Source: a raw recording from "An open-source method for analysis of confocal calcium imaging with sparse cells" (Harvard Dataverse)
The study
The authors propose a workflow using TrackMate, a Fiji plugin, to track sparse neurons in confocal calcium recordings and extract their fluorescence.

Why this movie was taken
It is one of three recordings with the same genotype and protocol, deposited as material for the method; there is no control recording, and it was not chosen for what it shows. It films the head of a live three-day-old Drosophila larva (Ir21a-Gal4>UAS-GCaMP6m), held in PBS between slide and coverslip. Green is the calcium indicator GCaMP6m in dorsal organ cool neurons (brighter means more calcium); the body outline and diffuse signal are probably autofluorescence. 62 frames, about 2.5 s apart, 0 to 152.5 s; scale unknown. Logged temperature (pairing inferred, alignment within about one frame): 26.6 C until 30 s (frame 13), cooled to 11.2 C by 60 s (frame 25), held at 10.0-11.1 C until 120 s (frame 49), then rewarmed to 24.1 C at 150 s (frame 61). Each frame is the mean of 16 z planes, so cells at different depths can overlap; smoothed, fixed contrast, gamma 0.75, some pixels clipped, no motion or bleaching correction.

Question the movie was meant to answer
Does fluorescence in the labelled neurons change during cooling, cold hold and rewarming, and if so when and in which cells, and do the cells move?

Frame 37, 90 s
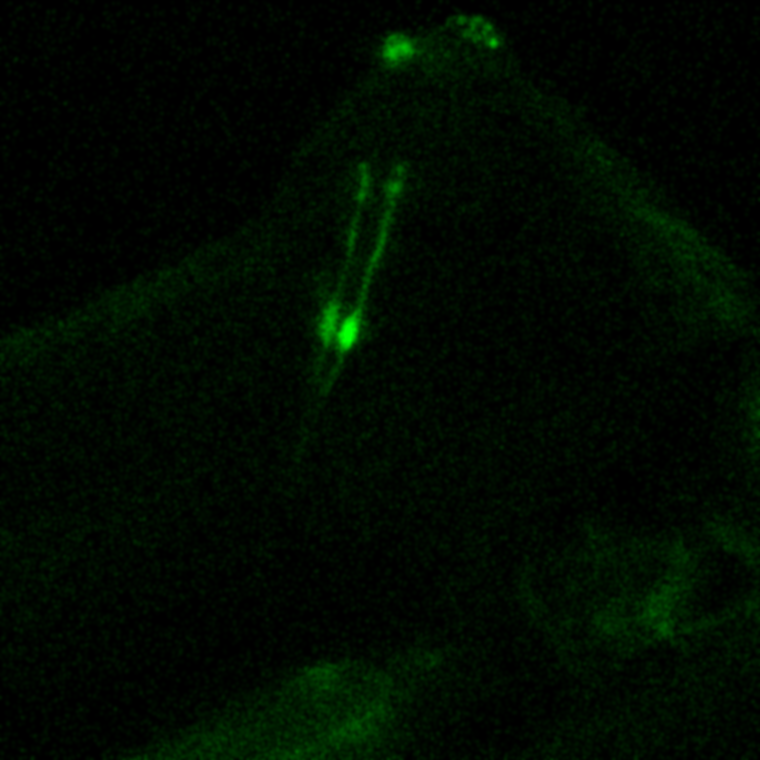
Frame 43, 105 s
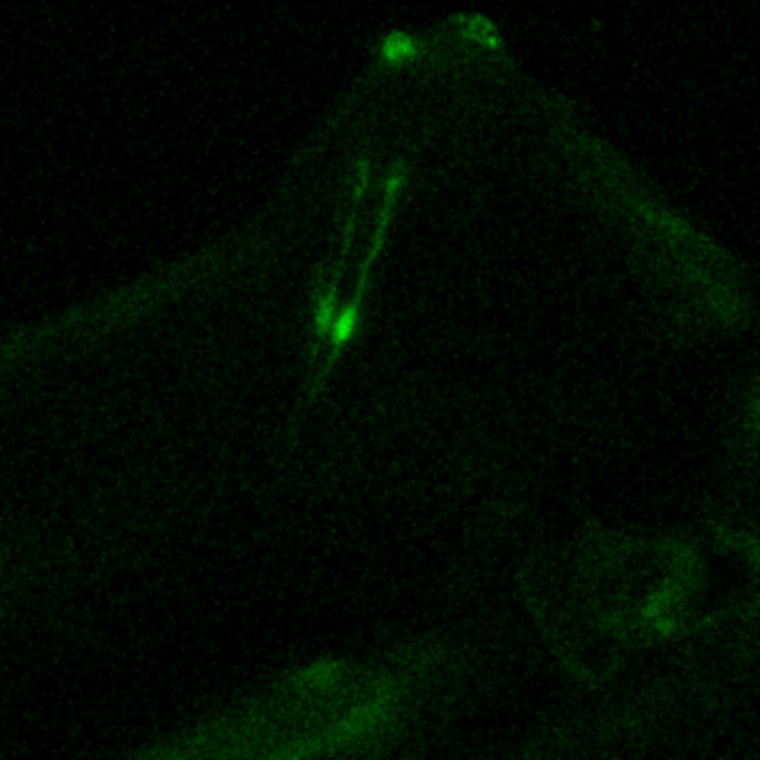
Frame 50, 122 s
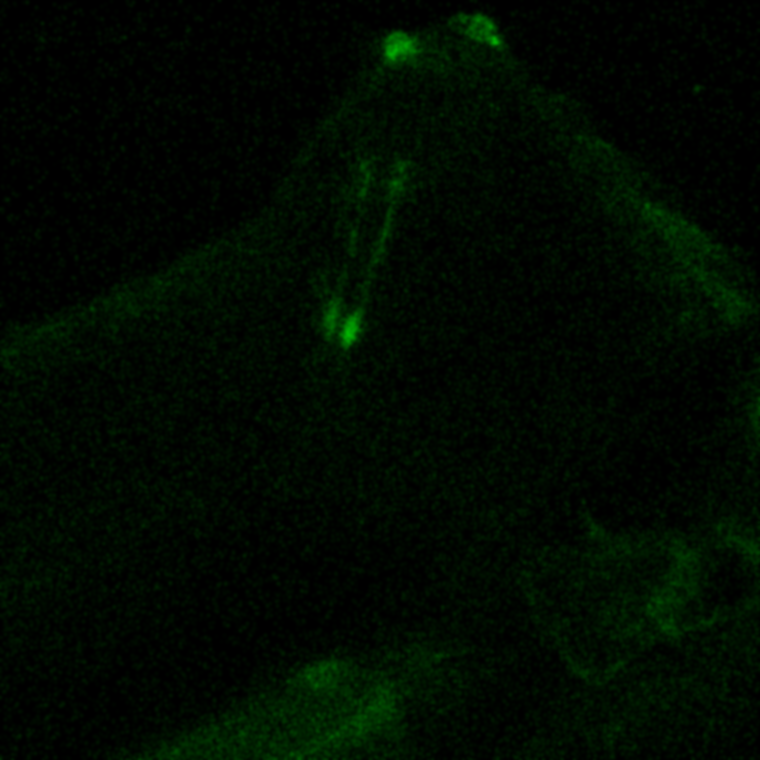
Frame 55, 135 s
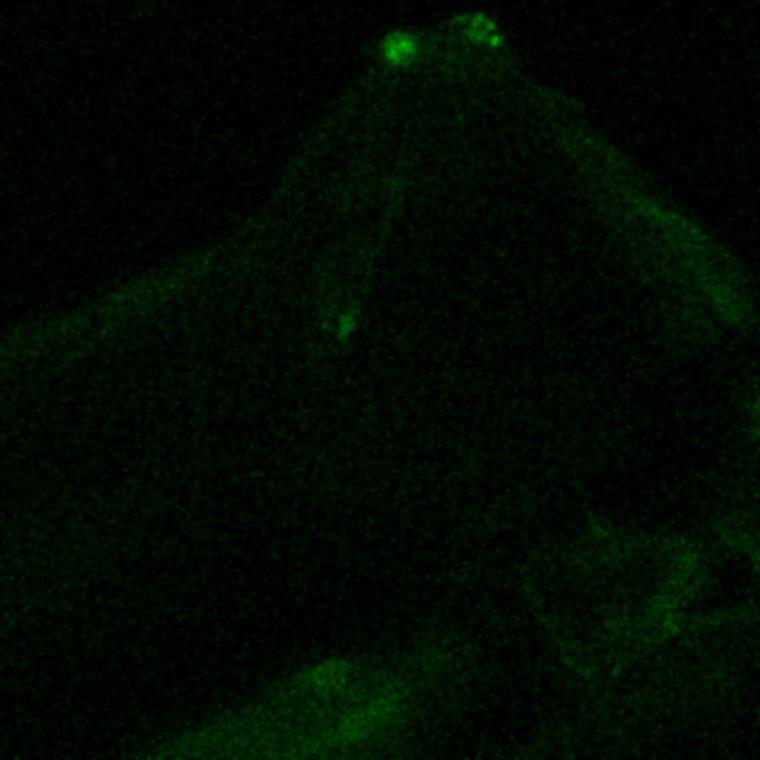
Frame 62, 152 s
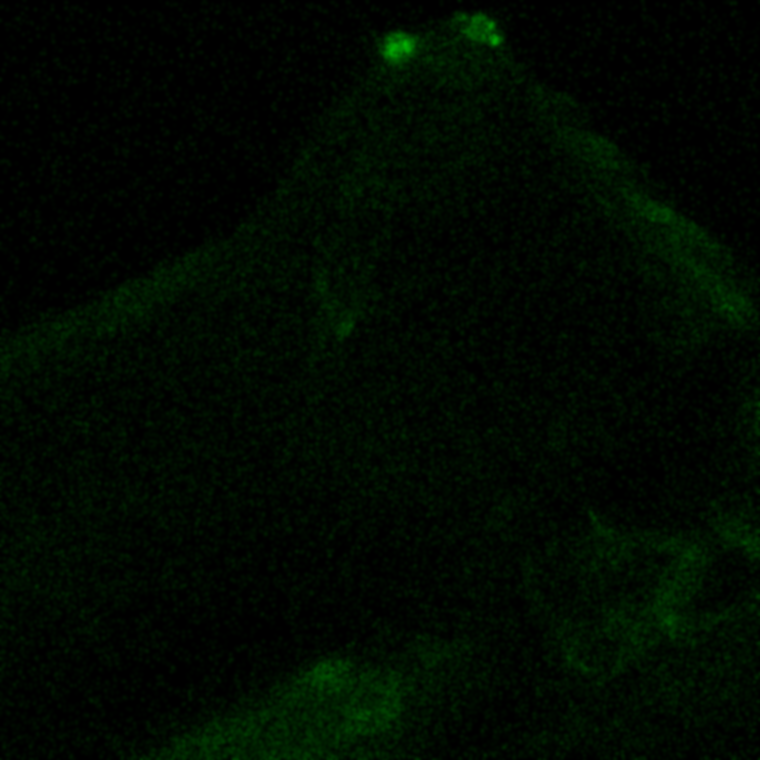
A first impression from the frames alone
Shut-off within one frame of rewarming, while the larva is still near 11-14 °C. Seen in frames: elevated signal persists to 120 s. Both cell bodies then lose about a third in a single 2.5 s frame, and the first cell reaches its 26.6 °C starting level by about 128 s, when the average logged ramp suggests only about 14 °C. The same cell was strongly bright when it passed through that range during cooling. Inference: a signal held up mainly by slow cold clearance or slow indicator unbinding should not collapse this fast after about 1 °C of warming, so calcium entry was probably still active through the hold and was then actively cut off. The response therefore has strong hysteresis against temperature, and a very small positive rate may be enough to close the pathway. A rapid drop on warming is already reported for these cells (PMC8055001), so the new part would be the sensitivity and speed.

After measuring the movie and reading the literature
Cool-sensing neurons dim within seconds of rewarming
In all 7 cool-sensing cells measured in three fly larvae, the calcium signal that stayed raised through a minute in the cold lost at least half of its excess within about 5 seconds of rewarming, while the log still read only about 11-14 °C; a rapid drop on warming is already published for these cells.

Larval Drosophila have three cool-sensing neurons in each dorsal organ. The animals were cooled from about 27-29 °C to about 10 °C, held for a minute and rewarmed. The first reader noticed that the cells dim almost as soon as rewarming starts.

What cannot be tested comes first. There is no mutant, electrical recording, inert fluorophore, small warm step or raw temperature log, so the cause is inferred, and the claim covers only 7 cells in 3 larvae.

The observation holds. In 7 of 7 cells the excess signal is at or below half by 125 s, with half-times of 2.7-4.8 s, when the log had risen 1.1-2.6 °C. In the main movie both cells lose about a third in the first frame (30-37% depending on the ROI), and the right cell is back at its warm baseline at 127 s, log 14 °C, where it had been almost four times brighter on the way down. Nothing is saturated then, and non-neuronal patches barely change.

Some measurements go against the strongest wording. The one-frame drop exceeds the cell's worst hold fluctuation in only 5 of 7 cells. Return to baseline by 128 s holds in 3 of 4 usable traces. In temphold_4 a third of the signal had gone before logged rewarming. It is a decay over seconds, not a shut-off within a frame.

What does it mean? A signal that clears in 4-7 s cannot be left over from a minute earlier, so calcium was probably still entering during the hold. Warming by 2-4 °C would ordinarily speed clearance 1.25-1.6-fold; the decline quickens about 6-fold to 30-fold. Entry during the hold, then cut off, is therefore the best reading. Whether the fall follows time since warming or degrees warmed is only hinted at by three larvae. Small warming rates were not tested, and hysteresis is what any cell sensitive to rate of change shows.

The projection could mix neighbouring cells and hide a thin axon leaving the stack; it would not produce the same sustained fall in all 7 cell bodies, one movie of which hardly moves.

The main result is in print. The same laboratory reported that these cells barely decline over a 60 s cool hold but drop rapidly on warming, in 7 cells from 3 animals (PMC8055001, S4 Fig caption), likely these recordings. They later timed such deactivation (PMC9701816). The methods paper could not be opened. What is left is a half-time per cell, and a weak hint in 2 of 3 larvae that the axon goes dark first, which coincides with tissue movement.

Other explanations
A. Slow cold clearance or slow unbinding held the signal up, and warming released it (about 5%). For: both are slower in the cold. Against: a 6-fold to 30-fold change for 1-4 °C. Not tested with an inert or faster indicator.
B. Log misalignment, or warming that began before 120 s (about 15% that it changes the picture). For: pairing is inferred, hold temperature wanders by about 1 °C, temphold_4 sags 33% beforehand, and one temphold_1 cell and its axon dip at frame 49. Against: onset-to-offset interval agrees within a frame; a one-frame shift still puts the main right cell's crossing at 15.3 °C.
C. Motion or focus (about 5%). For: tissue jumps at frame 50 in main, and slides at 50-51 in temphold_1. Against: temphold_1 moved about 7 px at frame 46 and its lower and one upper cell kept their signal (0.99-1.00 of hold), and temphold_4 barely moves yet falls.
D. Bleaching or temperature-dependent brightness (under 3%). Against: too abrupt; patches lose 10-34% over the whole movie. Bleaching may contribute to the final undershoot.
E. Active inhibition by warming, for example from warm cells (about 20%, not exclusive with the best explanation). The undershoot would fit; cannot be separated here.

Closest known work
Nearest: PMC8055001 (opened, text only): same cells, indicator and cold hold, and the rapid drop on warming (S4 Fig). Left as new, and small: a half-time and decay constant per cell, and the degrees warmed at half-fall; the passages read do not give these.
PMC9701816 (opened): times cool-cell deactivation to 50% of maximum from the start of warming; temperature cycles, no long hold in the passages read.
PMC10641456 (opened): cool cells respond to sine waves with peak rate 0.0045 °C/s around 17 °C; no cold hold.
PMC4851551 (opened): signal rises on cooling and falls on warming, 14-20 °C; depends on Ir21a and Ir25a; no hold.
PMC11459462 (opened): A-type and B-type cool cells with different dynamics.
Klein 2015 (PMC4299240) could not be opened. The adult phasic-sensor paper and the 2021 opponent-thermosensor paper were not found.

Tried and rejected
Automatic tracking of the left main cell merged with the right one; dropped, and remeasured from fixed offsets and re-tracked. My first statement that the three movies share one decay constant was narrowed: the box time constant depends on the floor chosen (main 4.2-6.7, temphold_1 3.3-5.7, temphold_4 3.2-6.2 s), so equality is not shown. Tissue jumps as an internal thermometer were rejected, since tissue also moves at frames 10-12 and 46. Projection and processing: the mean of 16 planes lets neighbouring cells mix and hides loss of thin axons from the stack; each stack takes about 2.5 s, which limits timing to about a frame; clipping of single planes before averaging cannot be excluded and would flatten the bright phase, understating rather than creating the fall. Gamma was undone; spatial smoothing does not mix frames, so none of these would produce a sustained fall in all 7 cells.

